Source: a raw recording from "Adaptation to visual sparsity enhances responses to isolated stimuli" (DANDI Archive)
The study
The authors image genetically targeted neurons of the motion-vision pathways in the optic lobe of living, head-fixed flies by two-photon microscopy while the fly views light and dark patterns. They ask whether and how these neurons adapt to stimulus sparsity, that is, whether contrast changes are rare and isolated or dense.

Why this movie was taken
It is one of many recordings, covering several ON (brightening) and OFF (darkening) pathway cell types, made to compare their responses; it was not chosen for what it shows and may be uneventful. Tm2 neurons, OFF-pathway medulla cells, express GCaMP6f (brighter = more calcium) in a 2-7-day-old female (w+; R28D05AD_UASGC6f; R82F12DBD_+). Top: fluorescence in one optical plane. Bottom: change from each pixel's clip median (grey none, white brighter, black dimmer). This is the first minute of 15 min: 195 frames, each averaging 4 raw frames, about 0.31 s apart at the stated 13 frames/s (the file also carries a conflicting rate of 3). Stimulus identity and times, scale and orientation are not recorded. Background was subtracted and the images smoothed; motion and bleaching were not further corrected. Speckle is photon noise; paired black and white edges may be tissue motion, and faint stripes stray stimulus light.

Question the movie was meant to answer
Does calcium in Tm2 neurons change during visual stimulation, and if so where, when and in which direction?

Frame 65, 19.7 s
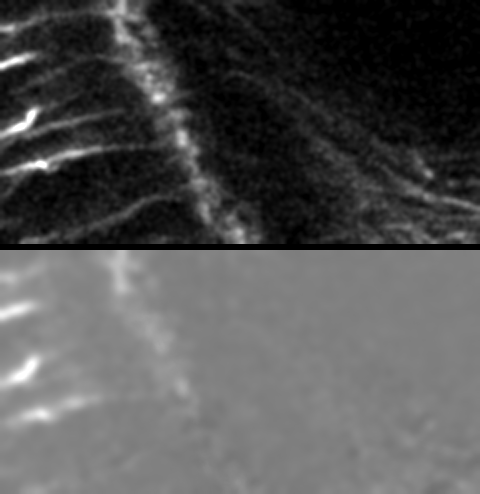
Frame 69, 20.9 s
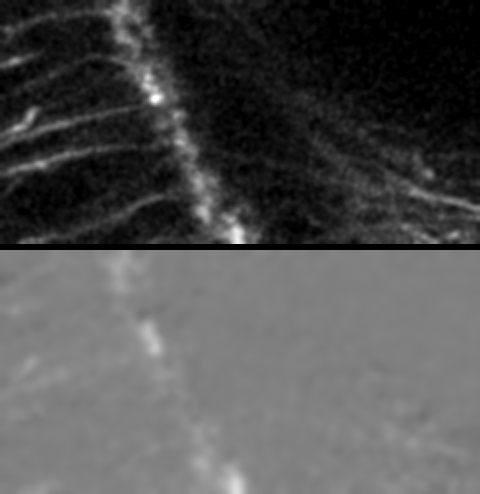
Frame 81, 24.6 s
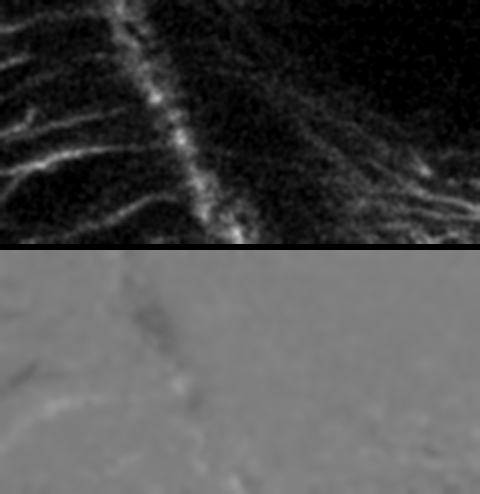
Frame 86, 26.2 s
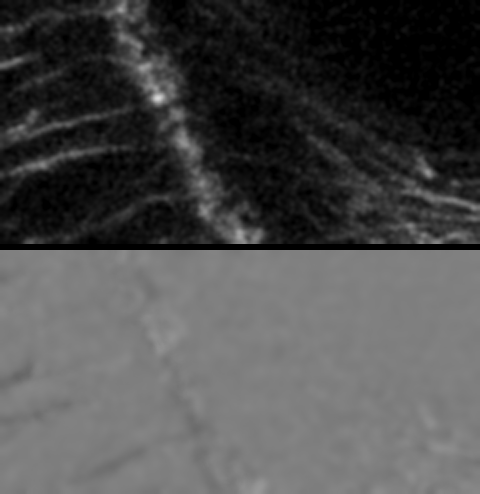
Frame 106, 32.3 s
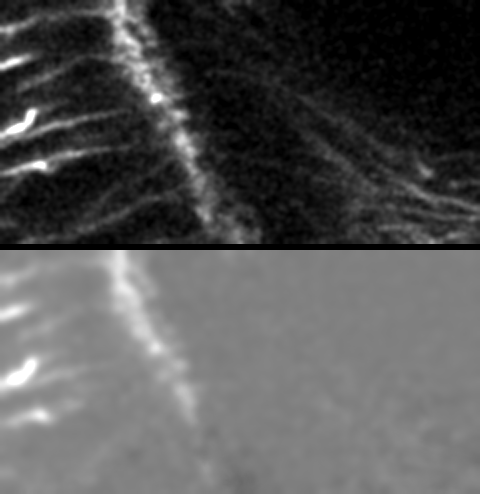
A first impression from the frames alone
The lag between neurites and band changes sign with sweep direction. Seen: in upper-first responses the neurites lead. At 19.7, 32.3 and 56.6 s the hooked process and middle neurite are high while the adjoining middle or lower band is weak or below median. In lower-first responses the band can lead: at 37.2 s it is bright while the middle neurite and hook sit at or below median, and at 49.2 s the band is strong beside a modest middle neurite. Inference: this weakens the earlier idea that varicosities simply load faster or slower than fibres, because such kinetics should have a fixed sign. More likely, a visible neurite and the band next to it often belong to different columns, because columns run obliquely through the plane. The alternative, a true change in signal flow within one cell, would be more surprising.

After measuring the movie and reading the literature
Apparent lag flip reflects neighbouring visual columns
Three fine fibre stretches of fly Tm2 cells seem to lead the bright band in one sweep direction and trail it in the other, most likely because they were compared with cells that look at another point in space.

Not testable here: no cell can be traced through a single plane, and raw-rate timing is unavailable. So the question is whether image regions, not identified cells, behave as the reader says.

Tm2 cells repeat once per column of the eye map, so a moving stimulus should light neighbours in sequence, and in reverse when it returns. The movie shows four lower-first (43, 82, 123, 162) and four upper-first (66, 107, 146, 186) responses; that these are moving edges is inferred.

The quoted frames are largely right, except that the hook is already high at frame 161. Against the middle band, the distal middle neurite, hook and upper-middle fibre have the expected sign in 20 of 24 sweep comparisons, with positional terms of -0.24 to -0.27 frame whose intervals exclude zero. The upper fibres do not flip reliably against the upper band.

The flip vanishes for the fibre stretches that reach the band. Five stretches against their own entries average -0.01 frame [-0.04,+0.04]; four of five are within 0.03, the fifth is -0.10 [-0.17,+0.02]. The seemingly single middle neurite changes time tag abruptly at x 40-50 px. Since I first chose that split from the map, I repeated it with held-out sweeps: same position and sign in 36 of 36 partitions of eight sweeps.

Activity outside the sweeps gives a partly independent check. Five of seven stretches have a local band partner, four beside their entry. The hook and distal middle neurite, on which the flip rests, have none, so their column is known only from sweep timing.

In a second fly, four fibres against the band on their image row have the flip sign in 16 of 16 half-maximum lags (14 of 16 by centroid). Against their entries the positional term is -0.04, -0.11, 0.00 and +0.23, the last a poor match. Two other movies were not testable.

The reader's favoured explanation, different columns, is therefore supported as inference. Its other inference goes too far: position and kinetics add, so the flip does not rule out fixed kinetics. Fibres lead in 27 of 40 matched comparisons, but half-maximum timing and the second fly do not confirm it. Within-cell direction-dependent flow is not needed, yet single-fibre limits reach 50 ms.

Scan timing cancels between directions, and the effect survives without registration or smoothing. Projection of separate fibres into one apparent process is part of the explanation. Column order of Tm2 is known from electron microscopy. The source paper could not be opened. This is ordinary retinotopy, and a caution about pairing fibres with nearby terminals by eye.

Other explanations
1. Direction-dependent signal flow within one cell: about 4%. It predicts flips along a continuous fibre and its entry. The pooled d of five fibres is -0.01 [-0.04,+0.04] frame, but single-fibre intervals reach 0.17 frame (about 50 ms), cells are untraced, and u3 leans to a flip (-0.10 [-0.17,+0.02]). If the middle neurite really were one cell, its distal-proximal lag of -0.25/+0.35 would be a within-cell flip; only the abrupt step speaks against that.
2. Fixed fibre-band kinetics as the cause of the flip: about 2%. It cannot reverse sign. It may coexist: in matched pairs the fibre leads in 27 of 40 sweep comparisons, 7 of 8 for each of upper-middle and low; pooled k -0.04 [-0.08,-0.003]. Half-maximum timing of the low fibre (+0.03, +0.02) and the replicate (centroid k +0.09, +0.23, +0.12, -0.19) do not support it.
3. Projection or haze in one plane making separate fibres look joined: this is part of the favoured explanation, not excluded or separately measured.
4. Line scan, frame averaging, motion, smoothing: about 3%. Scan delay (at most 77 ms) cancels in d; d is unchanged without registration or smoothing. Averaging to 0.31 s blurs timing.
5. Noise or chosen frames: about 3%. 20 of 24 expected signs and the replicate argue against it; small n and weak permutation tests argue for caution.

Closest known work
PMC6797552 (opened, passages), nearest: EM of the second optic chiasm; Tm1, Tm2 and Tm9 are one per column and innervate corresponding medulla and lobula columns. Same: the column order that explains the finding. Differs: anatomy, no calcium timing. Left as new: only a functional example that a fibre and the band beside it in one plane can belong to different positions.
PMC8371135 (opened, passages): GCaMP6f imaging and receptive fields of inputs to T5, including Tm2. Same: cell class and indicator. Differs: passages read do not compare fibre and terminal timing for opposite sweeps.
PMC8658541 (not opened, abstract opening): receptive-field mapping with moving or flashed bars and edges; differs in the question.
PMC10654506 (not opened, abstract opening): axon and target retinotopy in mouse; differs in species and question.
Reversing sweeps to separate position from delay is standard (established knowledge, not a tool result).

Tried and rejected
Corrections to the first version: half-maximum intervals exclude zero in five coarse pairs, not four; the other upper fibre (u3) peaks at y=42, not at its entry (y about 62); the hook and distal neurite have no localised quiet-time partner; 'change together within the limits' is narrowed, since single fibres are uncertain by up to 50 ms.
Per-event half-maximum was coarse at 0.31 s (event 162), so averaged centroids are the main measure. By half-maximum, coarse midR-B3 gave d -0.13 [-0.33,-0.01], permutation p 0.23, against the matched reading. Large ROIs mixed two segments in the middle neurite; local tracing separated them.
In rec_16123898 the band near (305,195) had inconsistent onsets and was not used; faint fibres n2 and n3, earlier set aside as noisy, are now reported. Tracing and raw-rate onsets could not be done.

